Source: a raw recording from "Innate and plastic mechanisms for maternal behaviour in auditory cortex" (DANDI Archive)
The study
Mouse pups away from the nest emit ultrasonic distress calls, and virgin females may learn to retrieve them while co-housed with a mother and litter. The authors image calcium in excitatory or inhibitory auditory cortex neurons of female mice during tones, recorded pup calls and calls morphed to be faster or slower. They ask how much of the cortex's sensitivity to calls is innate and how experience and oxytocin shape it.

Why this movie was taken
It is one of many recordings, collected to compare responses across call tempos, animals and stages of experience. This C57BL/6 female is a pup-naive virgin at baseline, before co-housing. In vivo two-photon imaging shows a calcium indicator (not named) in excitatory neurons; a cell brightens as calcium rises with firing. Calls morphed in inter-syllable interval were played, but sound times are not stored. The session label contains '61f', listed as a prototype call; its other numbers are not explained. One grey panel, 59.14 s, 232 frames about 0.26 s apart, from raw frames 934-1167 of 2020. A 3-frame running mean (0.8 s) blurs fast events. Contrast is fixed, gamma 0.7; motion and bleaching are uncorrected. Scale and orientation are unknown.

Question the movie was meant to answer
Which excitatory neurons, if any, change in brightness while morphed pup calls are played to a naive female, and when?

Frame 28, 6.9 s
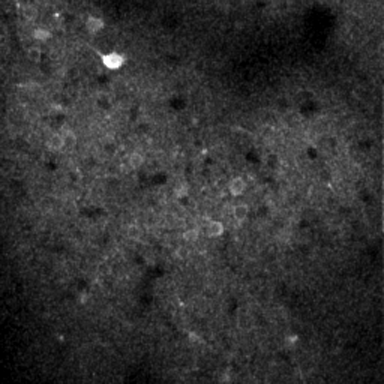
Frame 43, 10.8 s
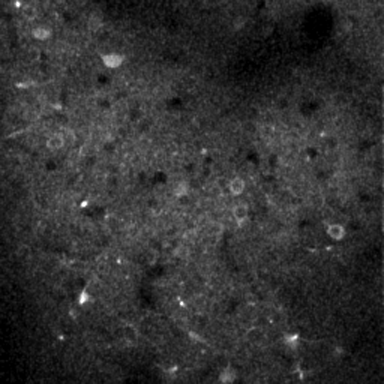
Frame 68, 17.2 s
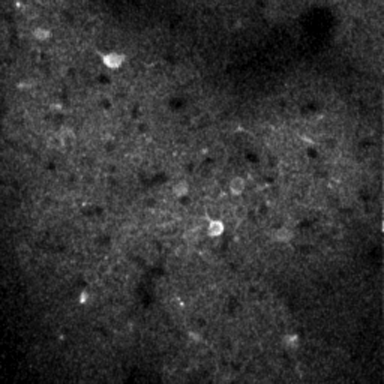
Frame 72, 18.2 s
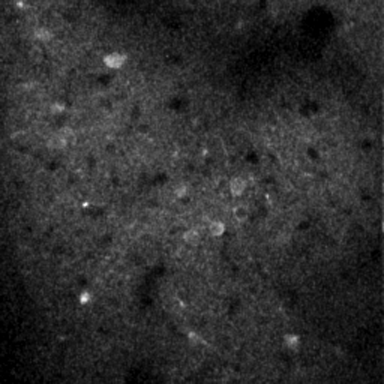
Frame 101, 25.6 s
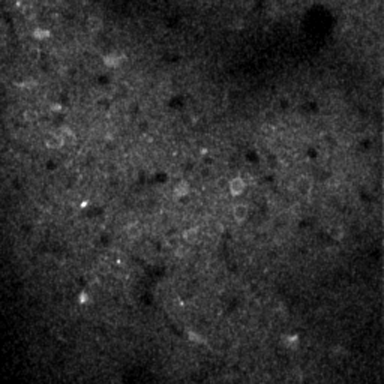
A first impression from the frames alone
Small ensemble flares together six times on a cycle of about 10 s in a pup-naive virgin. Seen: the same central soma is dark between events and flares near 7.7, 17.2, 27.6, 37.9, 48.9 and 58.6 s. Companions rise with it, and neuropil rises by roughly a tenth, while the ring-shaped cell beside it stays nearly constant. Established: neuropil signal pools many axons and dendrites, so a joint rise fits shared input. Inference: playback on a schedule is the likeliest drive, which would mean some excitatory cells respond to pup calls before any co-housing. Spacing of 9.8 to 10.6 s is also near the roughly 0.1 Hz range of vasomotion and slow arousal fluctuation, so an internal rhythm should be excluded.

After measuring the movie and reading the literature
Sound-timed neuron flares in a pup-naive mouse
In one female mouse that had never met pups, at least three auditory-cortex cells lit up together in all six recorded cycles, every 40 camera frames (about 10 seconds) on a clock set by the recording equipment, so they were most likely answering scheduled sound playback and not an internal rhythm, although no sound log or silent recording was available to prove it.

The decisive tests are missing: there is no stimulus log and no recording in silence. What can be tested is whether these flares follow the experiment's clock or one of the animal's own.

The description holds. In a naive female, the central soma flares six times in 59 s (dF/F 1.6-3.2, noise about 0.05), and an elongated body, a second soma and a process rise with it (r 0.83-0.94), while a neighbouring ring-shaped cell does not (r 0.23). The four structures each answer 5 of 5 complete trials and 0 of 5 sham times. Most sampled spots do not take part: 75 of 150 answer no trial, 11 answer all five. Neuropil rises about 11% on that side and 2-5% elsewhere. Motion, light leak, gain, averaging and registration do not explain it.

Counted from the start of the raw recording, 6 of 6 flares begin 0.5-2.4 frames after a multiple of 40 frames, or 10.24 s. An internal rhythm has no reason to know where the file began. The population signal has the identical best offset in the same mouse after retrieval (p=0.014) and in another never-co-housed mouse (p=0.0003), allowing any offset. In another baseline recording of this field the two somata and the body again answer 5 of 5, but 4-5 frames later; an offset picked on the first half predicted the second half best of 40.

Some results go the other way. Two of five other movies, from two other mice, do not lock significantly (p=0.17 and 0.36). After retrieval the named cells answer only 1-3 of 5 trials. The later baseline recording has a free best period of 41 frames.

Scheduled playback is therefore the likeliest drive (about 92%), but this is inferred. That pup calls specifically are needed, and any tempo preference, is untested. The claim covers one ensemble in one mouse, with population timing shared by one more.

The biology is expected. The source abstract already reports naive excitatory sensitivity to prototypical calls; its full text could not be opened. The nearest paper opened, PMC5830453, tested naive A1 neurons with pup calls by tagging and patching. What is left is modest: a recovered trial clock that could help align recordings archived without sound times.

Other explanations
1. Internal 0.1 Hz rhythm (vasomotion, infraslow arousal): about 3%. For: similar period; two of four mice do not lock significantly (958, 146). Against: 6 of 6 flares at the frame-counter phase, identical offset in 193 and 744, held-out prediction in 189. Vessel diameter was not measured. 2. Motion or focus: under 1%. Against: shift not locked, ring cell unchanged, 0/5. Axial focus was not measured directly. 3. Light leak or gain artefact: about 1%. Against: dark areas rise 2.2 vs 65.6 raw units in main, and tile rises range 0.005-0.194. In 744 the separation is weaker (dark 1.8 on 55, neuropil 9.3 on 210, i.e. about 3% vs 4%), but tile rises range -0.001 to 0.111. 4. Another trial-linked event: speaker or equipment noise, or sound-triggered arousal: about 3%. No silent control. 5. Companions explained by out-of-focus light from one cell: rejected for the separate bodies about 70-125 px apart with different amplitude orders; possible for the small spot (237,238), some neuropil and fine processes, which may belong to the same neurons.

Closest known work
Nearest opened: PMC5830453 (passages): A1 neurons of naive mice and mothers tagged by activity and patched, tested with pup calls including ultrasonic calls; in naive mice the tagged cells' responses were only slightly, not significantly, higher than controls. Differs: patch recording and tagging, known stimuli; no repeated population imaging of one ensemble. PMC7677212 (source; could not be opened, abstract read via record): same animals and question, with known tempos. PMC8387235 (opened, passages): played-back call responses in virgin left auditory cortex increase during co-housing; tetrodes and photometry. PMC3403242 (opened): call-evoked excitation in awake virgins and mothers, single units. PMC13321355 (opened, passages): brain-wide responses to calls in naive, experienced and mother mice. Left as new: only the recovered 40-frame trial clock and one example ensemble.

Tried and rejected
Fixed-offset p values reported earlier (193 p=0.001; 744 p=0.0002; 958 p=0.019) are replaced by tests allowing any of 40 offsets; 958 then loses significance (p=0.17). The chance figure of 1.8e-7 for six phases is dropped because its window was set after seeing the data. Locking in 189 at offset 0 fails (p=0.066, 0 of 150 spots). Process (240,128) answers only 1/5 in 189, so it is not a stable member. Reading tempo from event width (pooled 1.0-1.8 s) would be guesswork with unknown order. A drop of the central cell after co-housing (0.05-0.54 vs 1.93-3.19 dF/F) is not claimed: the field moved 13 px with registration correlation 0.58. Averaging: the 3-frame mean can advance half-rise by about a frame and widen events, but acts alike at all phases and cannot make a 40-frame cycle; the excerpt holds six cycles of about 50, so stability over the whole recording is unseen; no projection is involved (one imaging plane).

